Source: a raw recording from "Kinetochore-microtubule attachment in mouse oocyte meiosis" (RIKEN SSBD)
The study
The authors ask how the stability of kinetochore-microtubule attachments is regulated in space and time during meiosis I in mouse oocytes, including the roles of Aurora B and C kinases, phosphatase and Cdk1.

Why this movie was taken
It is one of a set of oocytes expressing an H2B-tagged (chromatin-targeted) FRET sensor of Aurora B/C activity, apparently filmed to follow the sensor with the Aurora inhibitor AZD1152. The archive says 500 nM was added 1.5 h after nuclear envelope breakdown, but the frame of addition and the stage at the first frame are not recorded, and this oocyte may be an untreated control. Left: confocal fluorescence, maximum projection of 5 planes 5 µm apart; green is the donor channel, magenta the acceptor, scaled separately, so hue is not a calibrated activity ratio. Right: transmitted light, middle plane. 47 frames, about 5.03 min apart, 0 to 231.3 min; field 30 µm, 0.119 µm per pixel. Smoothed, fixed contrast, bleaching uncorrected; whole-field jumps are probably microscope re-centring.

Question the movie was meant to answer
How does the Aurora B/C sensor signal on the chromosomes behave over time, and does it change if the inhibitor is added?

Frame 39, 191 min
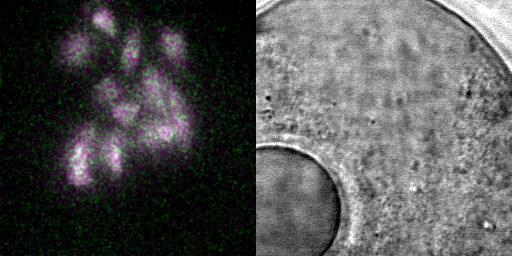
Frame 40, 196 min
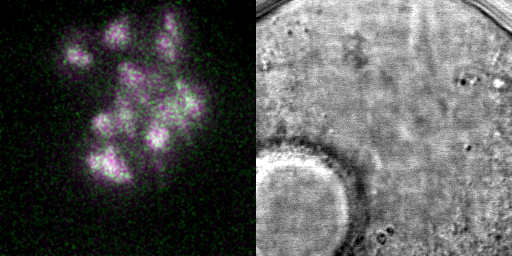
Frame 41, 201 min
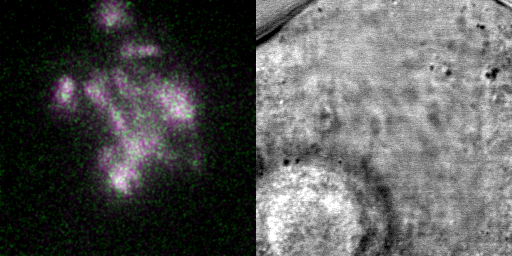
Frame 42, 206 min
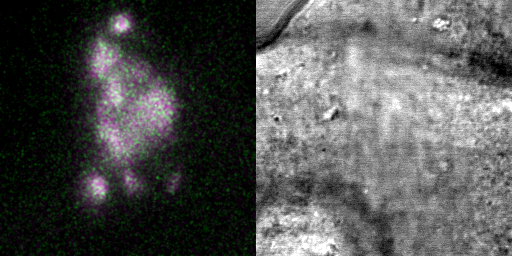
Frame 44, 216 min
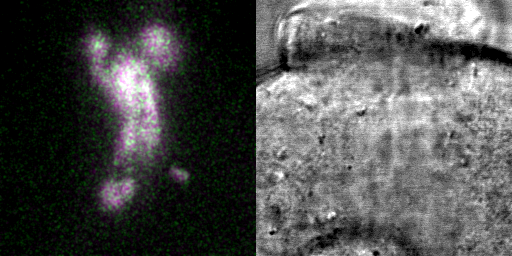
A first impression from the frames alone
Scattered bivalents collapse within about 10-15 min into a column along the division axis, as the surface notches. Frames: after more than 3 h without a lasting plate, the chromatin is scattered at 201 min. By 206 it is a compact group, and by 211-216 it is a bright band about 12 µm long and narrowing to about 5 µm. The surface notch appears in the same 5-min step. Known: normal congression builds a plate across the spindle before anaphase, and falling Cdk1 then changes spindle and cortex together. Inference: the collapse may be a cell-cycle-triggered bundling of the spindle, or chromosomes clumping at anaphase, that sweeps unaligned bivalents onto the axis. Late congression would look different. The background does not explain why gathering is so abrupt and so closely timed with furrowing.

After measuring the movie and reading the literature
Scattered chromosomes squeeze together as cell division starts
In the two of four filmed mouse egg cells that began to divide, chromosomes that had never lined up became a narrow column pointing at the bulging cell surface, within about 10-15 minutes in one cell and about 30 in the other; this looks like an early division with unaligned chromosomes, but its cause was not imaged.

The tests that would decide the mechanism cannot be run here: there is no z stack, no microtubule or cyclin marker, and no record of which oocytes received inhibitor. What follows is a projected shape change with an inferred cause.

The shape change is real in 2 of 4 oocytes, the two that begin to extrude a polar body. In L21, whose bivalents never form a lasting plate, width across the division axis falls from 10.1 to 5.6 µm between 196 and 211 min while the spread along the axis stays near 15 µm. The two-frame fall is eight times the median two-frame change. The notch is clear at 206 min and doubtful at 201. The chromatin had already shortened along the axis for an hour; some bodies stay outside; and the column broadens again to 9.8 µm by 231 min.

L17 repeats the direction but not the speed. Its hollow barrel of bivalents becomes parallel streaks and a rod, 15.6 to 5.0 µm wide in 30 min, as the surface indents, and ends as one mass. Narrowing starts before visible indentation. L7 and L4 do not divide in 231 min and show no comparable drop, although L7 slowly becomes narrow. The 10-15 min figure therefore rests on one oocyte.

Could projection have made this? In part. A simulation showed that rotating a thin group about the division axis can narrow it with little loss of signal, so conserved signal is no defence. It needed 50-90 degrees of turn, which both oocytes would have to make just at division. L17 keeps its in-plane axis within 9 degrees at frames 29-32 while width falls further from 8.2 to 5.0 µm, and stays compact afterwards. I keep rotation at about 10%.

The best reading is ordinary: an early, abortive anaphase with unaligned chromosomes. In normal mouse oocytes Cdk1 inactivation triggers anaphase and protrusion together, with midzone narrowing and chromosome aggregation. Aurora B/C loss gives misaligned chromosomes and polar bodies that start and retract. Together these predict chromosomes pressed onto the axis as extrusion begins. Narrowing without shortening favours the spindle over simple stickiness, and the granule-poor spindle zone appears to shrink at the same time, though that measure is one plane and focus-sensitive. Chromosome clumping probably adds to the later mass.

So the first reader's observation stands and its "bundling" idea is plausible but untested; the close timing with furrowing is not unexplained, since one trigger for both is established. Nearest opened paper: PMC6168559. What remains new is a measured description of unaligned bivalents narrowing onto the axis, in two cells, and the unread source paper may contain it.

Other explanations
1. Chromatin-intrinsic clumping at mitotic exit (Ki-67/PP1 type): about 15% as the main cause, and probably adds later. For: texture index in L17 keeps falling to 0.07-0.08 in a mass of SD about 3x2 µm. Against: during narrowing the length is kept (major SD 5.1 to 5.5 µm in L21, 6.5-7.3 in L17 frames 28-31), which isotropic clumping does not predict.
2. Rotation or focal change seen in projection: about 10%. For: planes are 5 µm apart; the field moves at L21 frames 40-42 and the long axis swings about 20 degrees; L17 turns about 40 degrees at frames 26-29; simulated rotation can narrow a group with signal kept. Against: the simulation needed 50-90 degrees of rotation about the division axis to reach its minimum, in both oocytes and both at division; in L17 the axis is steady within 9 degrees at frames 29-32 while width still falls 8.2 to 5.0 µm, though that is only the in-plane angle; bivalents lose their separateness and L17 stays compact in every later orientation. Partial contribution is not excluded.
3. Late congression to a plate: about 3%. Against: the column points at the dome and no two separating sets follow.
4. Squeezing by the furrow: about 2%. Against: the L21 column lies mostly below the notch; L17 narrows before indentation.

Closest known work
Nearest opened: PMC6168559 (opened). Same: in mouse oocyte anaphase I, midzone narrowing and chromosome aggregation over phases of about 12-13 min, with Cdk1-triggered protrusion. Differs: chromosomes are aligned and separate into two sets.
PMC3937256 (opened). Same: Aurora B/C loss or ZM447439/AZD1152 gives misaligned chromosomes and polar bodies that begin and retract. Differs: the passages read do not measure a collapse onto the axis.
What is left as new: the description and width measurement of unaligned bivalents narrowing onto the division axis, in 2 oocytes.
PMC4534787 (opened): review of the same phenotype class; no axial collapse in passages read.
PMC7341875 (opened): spindle movement and furrowing after anaphase onset, segregating chromosomes.
PMC8786303 (opened): Ki-67 clustering review, supports rival 1, not oocyte work.
PMC7363986 (opened): cites Yoshida et al. 2015; nothing on collapse in passages read.
PMC7571700 (not opened, abstract): C. elegans chromosome extrusion without bipolarity or segregation; related, another organism.

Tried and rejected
Conserved signal as proof against rotation: rejected by simulation. Loss of chromatin from the field. Focus jumps at frames 6, 15, 20, 39: no narrowing. Saturation: minor. Acceptor/donor ratio to identify treated oocytes: movies scaled separately, small changes. Peak counts as bivalent number: noisy. L17 frames 25, 33 and 39 are partly or wholly out of plane, so the large L17 fall at frames 39-41 is an artefact. My earlier statements that L17's axis held steady over frames 28-32 within 8 degrees, and that the L21 fall was ten times the frame-to-frame change, were corrected: steady within 9 degrees over frames 29-32; eight times the like-for-like two-frame median.

